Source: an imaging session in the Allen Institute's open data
# Somatostatin cells that follow pictures, and a knot of fibres that fills the gaps

In this patch of mouse primary visual cortex, seven somatostatin neurons behave much as their class is expected to. They respond when a picture appears and fall quiet when it fails to appear. Among them lies a small knot of fibres, labelled by the same genetic marker, that does nearly the reverse. Its strongest average response during an hour of flashed pictures comes when a picture is left out. It stays active for minutes after the pictures end, and it brightens when the mouse starts to run whether or not there is anything to see. That profile is usually attributed to VIP interneurons, the somatostatin cells' opponents in the circuit.

The seven cell bodies hold a smaller surprise. They respond faster to the second showing of a picture than to the first, and only then begin to adapt. A brief pause does not restore them.

## The circuit and the experiment

Somatostatin (Sst) interneurons collect excitation from nearby pyramidal cells and return inhibition to their dendrites. Their excitatory inputs facilitate, growing stronger with repeated use, so their inhibition tends to arrive late (Journal of Neuroscience, 2023, PMC10601374). They inhibit, and are inhibited by, interneurons that express vasoactive intestinal peptide, or VIP (eLife, 2020, PMC7591255). Experience matters too: in layer 4, Sst cells become more active as a stimulus grows familiar over days (Journal of Neuroscience, 2021, PMC8287992).

Here a four-month-old male mouse carried the calcium indicator GCaMP6f in Sst-Cre cells. One plane was imaged 31 times a second at a depth of 275 micrometres, roughly lower layer 2/3. The mouse had been trained to report changes among eight natural pictures and had met them in eleven earlier sessions. This was its first passive session, with no rewards or licking, and only its second with omitted pictures. It was free to run on a disc.

For an hour, a picture appeared for a quarter of a second every three quarters of a second. Each picture repeated until another replaced it, which happened 351 times, and 181 showings were omitted. Five minutes of blank grey screen came before and after. The session ended with ten showings of a 30-second film.

The field yielded nine signals. Seven came from clear cell bodies, called A to G here. One came from a dim cell body that responded weakly to pictures and is left out of the averages. The ninth came from a few bright specks with no cell-body outline, which I call the fibre cluster. They could be axon terminals or pieces of dendrite. Signal sizes are percentage changes in fluorescence after subtracting the surrounding glow, and uncertainties are standard errors.

## A fibre cluster rises when the picture is missing

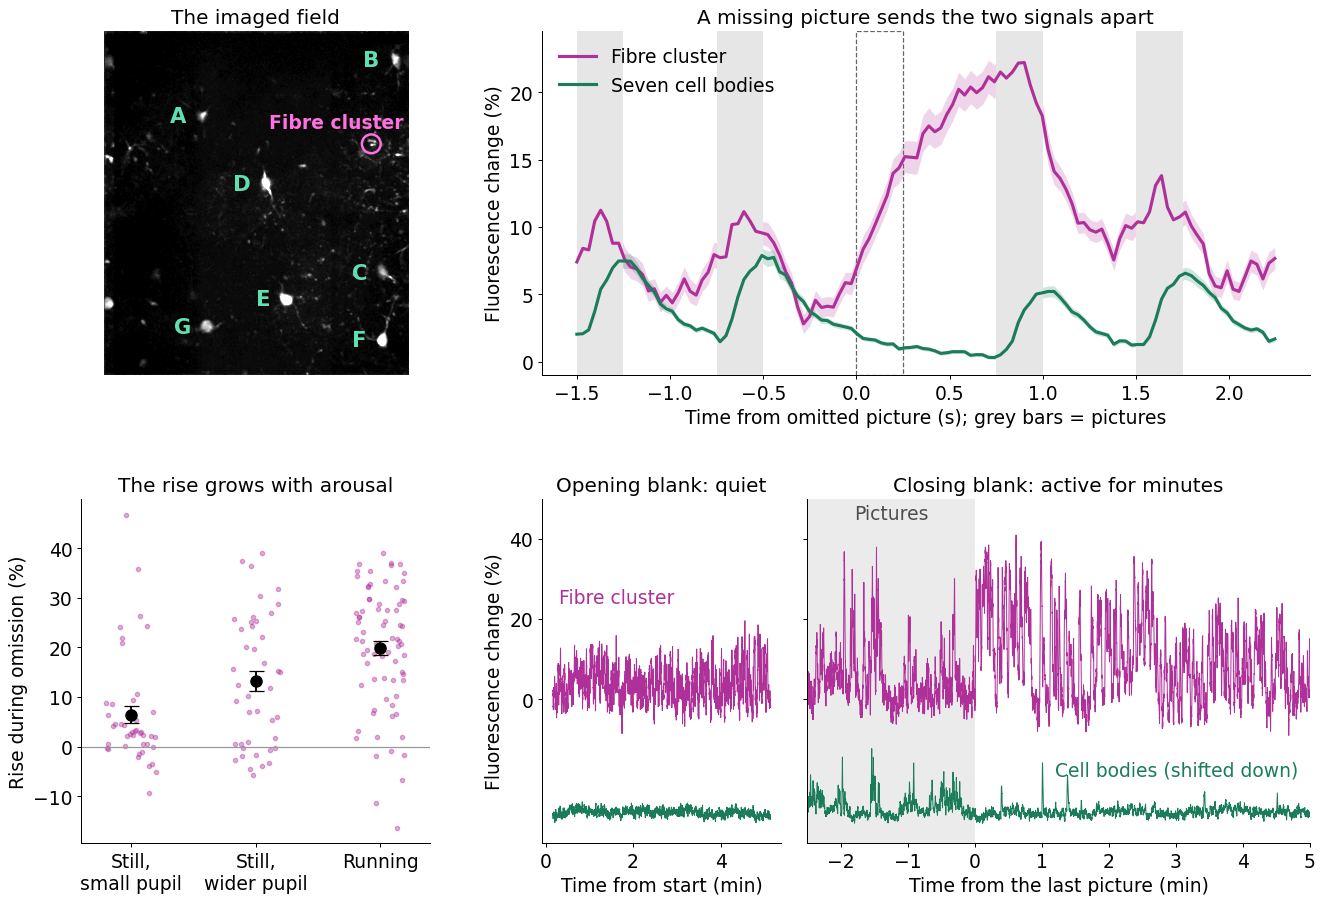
When a picture was omitted, every cell body simply continued to fade from its previous response. The fibre cluster climbed by 15 ± 1% and stayed high until the next picture brought it down. Over the same interval after an ordinary showing, it changed by less than 1%. On 57% of omissions, the climb exceeded a level reached on only 5% of ordinary showings.

The mouse did not cause this by moving. Its speed did not change during omissions, the tissue barely shifted on average, and the cluster still rose by 10% when the animal was standing still. Nor was the signal borrowed from the background, since it was seven times larger than the rise in the immediate surroundings.

Those surroundings did carry a faint copy. The mesh of fibres around the cluster rose by 2.3%, and its rise tracked the cluster's from one omission to the next, with a correlation of 0.84. The mesh around six of the seven clear cell bodies showed no rise, and that around the seventh only a trace. The omission signal therefore occupied a local territory, as the branches of one or a few neurons outside the imaged plane might.

This is unusual for the class. Across many sessions of this task, Sst cells on average dip slightly during omissions, while VIP cells ramp up (eLife, 2020, PMC7043888; iScience, 2025, PMC11787536). The fibres may belong to an uncommon kind of Sst neuron. They may also belong to a different cell type. This mouse line labels some fast-spiking parvalbumin cells, though only about 2 to 3% of labelled cells in upper visual cortex (Frontiers in Neural Circuits, 2013, PMC3857604). Nothing here identifies the parent cell.

## The rise may be release rather than surprise

A signal that grows when something expected is missing invites the label of prediction error. Two observations suggest a simpler account.

First, the climb began too early. The cluster reached its low point about 270 milliseconds before the next picture was due, and it was already rising in ordinary gaps, by about 3%. An omission let that climb continue. VIP cells in this task start to ramp at nearly the same moment (iScience, 2025, PMC11787536).

Second, the activity lasted far longer than a momentary surprise. When the pictures ended for good, the cluster spent 47% of the next minute more than 20% above baseline. Over the whole five minutes of blank screen the figure was 21%, compared with 6% during the last ten minutes of pictures, when the mouse ran about as much. The activity did fade, and in the final two minutes the figure was back near 6%. No cell body spent more than about 1% of the blank period at that level.

The omission rise also depended heavily on the animal's state, as either kind of signal might. It averaged 6% when the mouse was still with a small pupil, 13% when it was still with a pupil that was wide for that part of the session, and 20% when it ran.

My reading is that arousal supplies a steady drive to these fibres and each picture triggers inhibition that interrupts it. When no picture comes, the inhibition wears off. This account needs no prediction, although a fixed rhythm of pictures cannot separate recovery from learned timing.

Some evidence complicates it. Three of the eight pictures briefly excited the cluster, by 3 to 6%, so it either receives visual excitation as well or mixes fibres from different cells. Nor did a blank screen guarantee strong activity. During the opening blank the cluster almost never rose 20% above baseline, although the mouse ran for 40% of the time. In the middle of the picture hour, with as much running, it was as active as in the closing blank.

The omission response waxed and waned too, from 6% in the first ten minutes of pictures to about 20% in mid-hour and 10% in the last ten minutes. The early growth could suggest learning. However, the pupil was smaller early on, the mouse ran less towards the end, and the plane of focus appeared to drift, which matters greatly for such small structures.

## The cell bodies are selective among familiar pictures

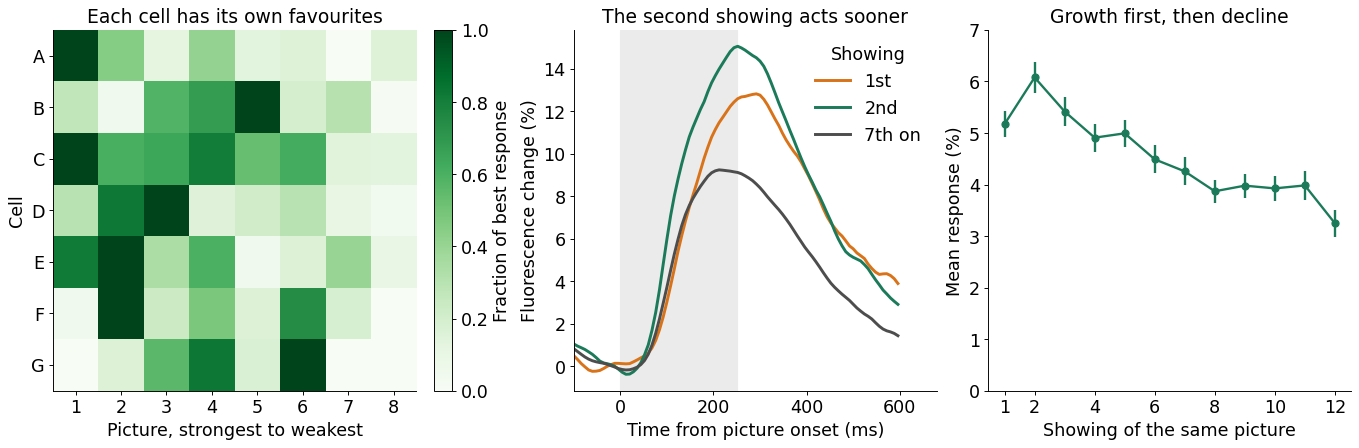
All seven cell bodies responded to pictures. Their mean response to their best picture ranged from 2.5% to 24%, and six of them reached half their peak within 90 to 140 milliseconds. Five different pictures were the favourite of at least one cell. Cell A responded to only one picture at more than half its best, cell C to six, and the others to two or three. The pattern of preferences largely held between the two halves of the hour, with correlations of 0.49 to 0.96.

These seven inhibitory cells alone identified the picture on 46% of single showings held out for testing, where chance is 12.5%. They also shared a bias: the most effective picture drove the group about eight times as strongly as the least effective.

Equal familiarity therefore does not bring equal Sst activity. Each cell probably samples its own set of pyramidal neurons, while some pictures excite this whole part of the visual map more than others. Dendrites here are likely to receive very different amounts of Sst inhibition from one scene to the next.

## The second showing is faster than the first

Simple adaptation would make the first showing of a picture the most effective. Here the mean response was 5.2% on the first showing and 6.1% on the second. It then declined, averaging 3.9% from the seventh showing onward.

The clearest change was in timing. For each cell's three best pictures, the group reached half its peak at 136 milliseconds on the first showing and 116 milliseconds on the second. All seven cells shifted in that direction, clearly so in cells A, D and E. The early part of the response, from 60 to 140 milliseconds, grew from 3.1% to 5.5%.

Further repeats mainly cost the cells the late part of their response. Between 250 and 400 milliseconds, the signal fell from 11.6% on first showings to 7.7% on well-repeated ones. The early part, at 3.6%, remained at least as large as it had been at first. A changed picture thus recruited these cells in a slow, prolonged way, and a repeated one more briefly.

The early boost was present whether the mouse was running or still, and in both halves of the hour. The growth in overall size was less dependable. It disappeared when the mouse was still, and it varied among cells: cell D gained by half, while cells B and C lost about a tenth.

Leftover calcium can make the indicator more sensitive, which might imitate facilitation. It could account for part of the early boost, since a changed picture's early response reached 4.0% when it followed another of the cell's three best pictures. But a changed picture was equally slow whether the picture before it had driven the cell strongly or weakly, at 136 and 140 milliseconds. The gain in speed seems to require the same picture again. A plausible mechanism is that the first showing primes the particular synapses it uses, while slower adaptation of the pyramidal cells gradually removes the sustained drive. Calcium imaging cannot test this directly.

## A pause does not refresh the cells

If the decline were fatigue that cleared within a second or so, an omission should enlarge the next response. It did not. The response after an omission was 0.87 times that expected for the same picture, repeat number and behavioural state, a borderline reduction. Allowing for the fading tail of earlier responses lowered the estimate to 0.73. Cells E and F were clearly weakened, whereas cell B tended, if anything, to recover.

The preceding picture had an effect in the same direction. The response to a changed picture was 1.22 times larger when the previous picture was one of the cell's four better ones than when it was one of the four poorer ones (p = 0.003 against shuffled sequences). Cells B, E and F accounted for this.

In some Sst cells, then, recent activity appears to help the next response, and silence lets that help lapse. Synaptic facilitation could do this, but these size effects are also just what the indicator's sensitivity to leftover calcium could produce. Lingering inhibition from VIP cells is another candidate. The fibre cluster showed no sign of being the suppressor, since larger omission rises did not predict weaker responses in the cell bodies afterwards.

## Running amplifies the cell bodies but activates the fibres

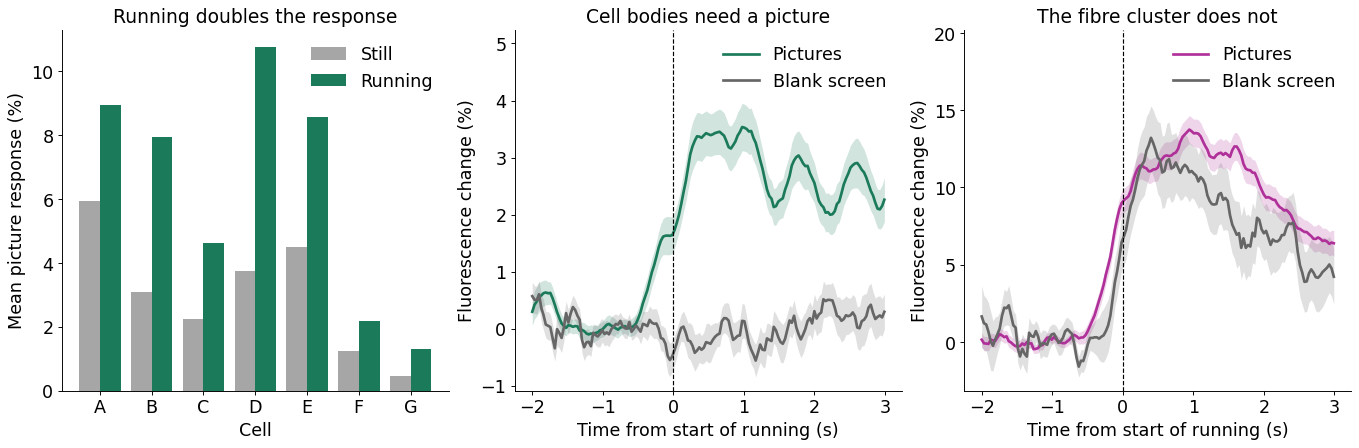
The mouse ran in short, slow bouts, averaging about 5 centimetres per second, during 36% of showings. Running doubled the cell bodies' mean picture response, from 3.0% to 6.3%. Every cell gained, by a factor of 1.5 to 2.9, well beyond what arose when the running record was shifted in time. The effect held in both halves of the hour and when the eye was near its usual position. Running was not essential: in the still mouse, responses were 1.4 times larger when the pupil was wide for that part of the session than when it was narrow.

This amplification needed something to amplify. At 179 running starts during pictures, the cell bodies brightened by 3.0 ± 0.3%. At 21 starts in front of the blank screen they did not change (−0.2 ± 0.2%). The fibre cluster rose about equally in the two settings, by 12% and 11%, though about three times as much in the closing blank as in the opening one.

Earlier work found that running boosts Sst cells during visual stimulation but hardly affects them in darkness, when VIP cells still respond (eLife, 2016, PMC5030095). In that study, however, a plain grey screen was enough to reveal the boost. For these seven cells it was not. They probably inherit much of their gain from visually driven pyramidal cells, while the fibres' parent cell may receive a more direct arousal input.

During pictures, both signals began to rise about 0.3 to 0.4 seconds before the disc turned, and before the pupil had widened appreciably. The tissue began to shift slightly at about the same time, however, so the mouse was probably already adjusting its posture. The lead is not evidence that these cells take part in the decision to run.

## A film drives far larger signals than the pictures

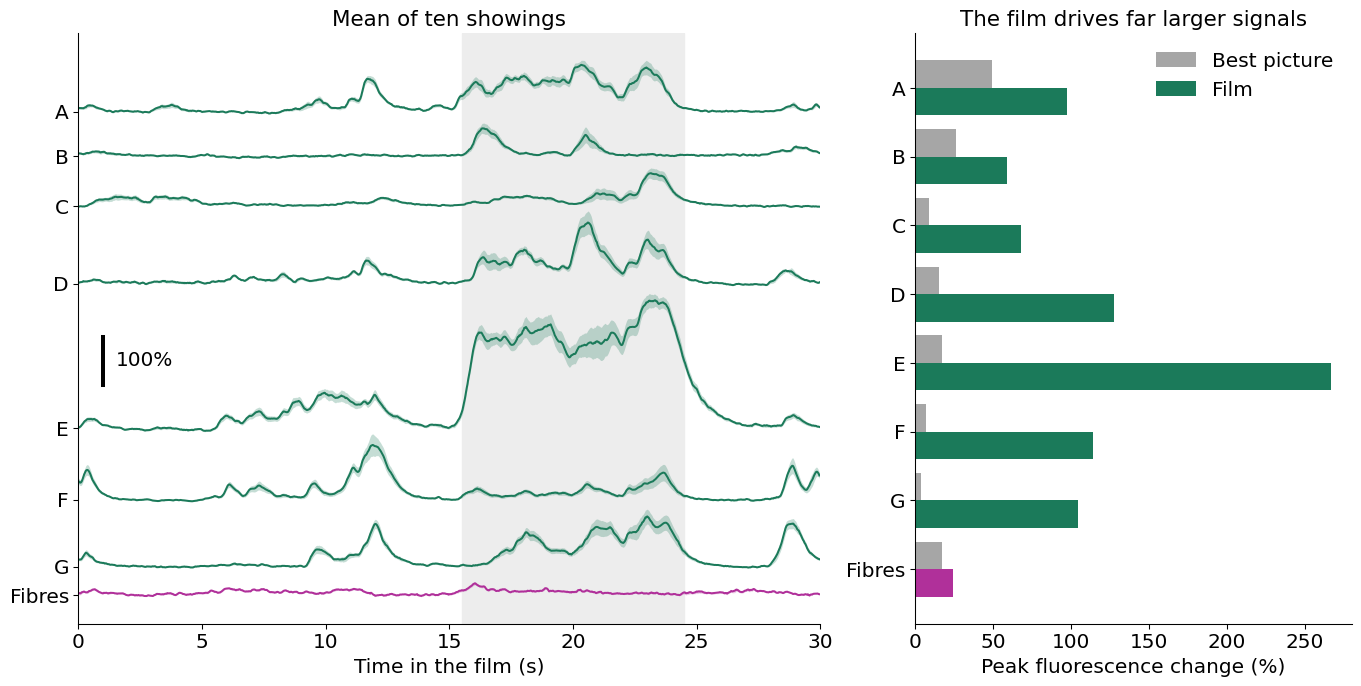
The film drove the cell bodies to average peaks of 59% to 267%. These were 2 to 29 times the average peaks evoked by each cell's best picture in the last quarter hour of pictures, with a median of about eight. Single picture showings reached such heights in four cells, but rarely. The film responses repeated well, with correlations of 0.53 to 0.90 between showings. One nine-second passage, shaded in the figure, held 70% of the group's activity, and cell E stayed above half its peak for almost all of it. The fibre cluster again stood apart. It peaked at only 24% and bore little relation to the cell bodies' time course, with a correlation of 0.15.

Cell G was the extreme case. Only 11 of 4,617 picture showings raised it by more than 25%. Five of those fell within about 15 seconds, when the mouse roused from an 80-second rest and its pupil widened by half while the cell's favourite picture was showing. Judged on pictures alone, G was nearly silent. In the film it reached an average peak of 105%.

The mouse was more aroused during the film, but that explains only part of the difference. Film peaks remained large in moments when it stood still, and the average peaks were 1.6 to 13 times the late picture responses during running. Continuous stimulation lets calcium accumulate, so these ratios should not be read as ratios of firing rate. Sustained, moving input is also what facilitating synapses should favour. The film differed from the pictures in duration, motion, content and familiarity, and the session cannot say which mattered most.

## What this field suggests

These observations come from seven cell bodies and one cluster in a single mouse. The cells were found because they were visible and active, and slow drift brightened three of them and dimmed four over the session, by up to twofold. Comparisons between neighbouring showings are therefore firmer than comparisons across the hour.

Within those limits, the Sst cell bodies report visual drive. They are selective for the scene, scaled by arousal and quickened by one repetition. The fibres show that the same genetic label can also carry a signal that grows with arousal and climbs when a stream of pictures is interrupted. If those fibres release inhibition, a gap in the visual stream would shift the source of inhibition in their small territory, even as the neighbouring Sst cells fall silent. Testing that guess would require tracing them back to their cell body.

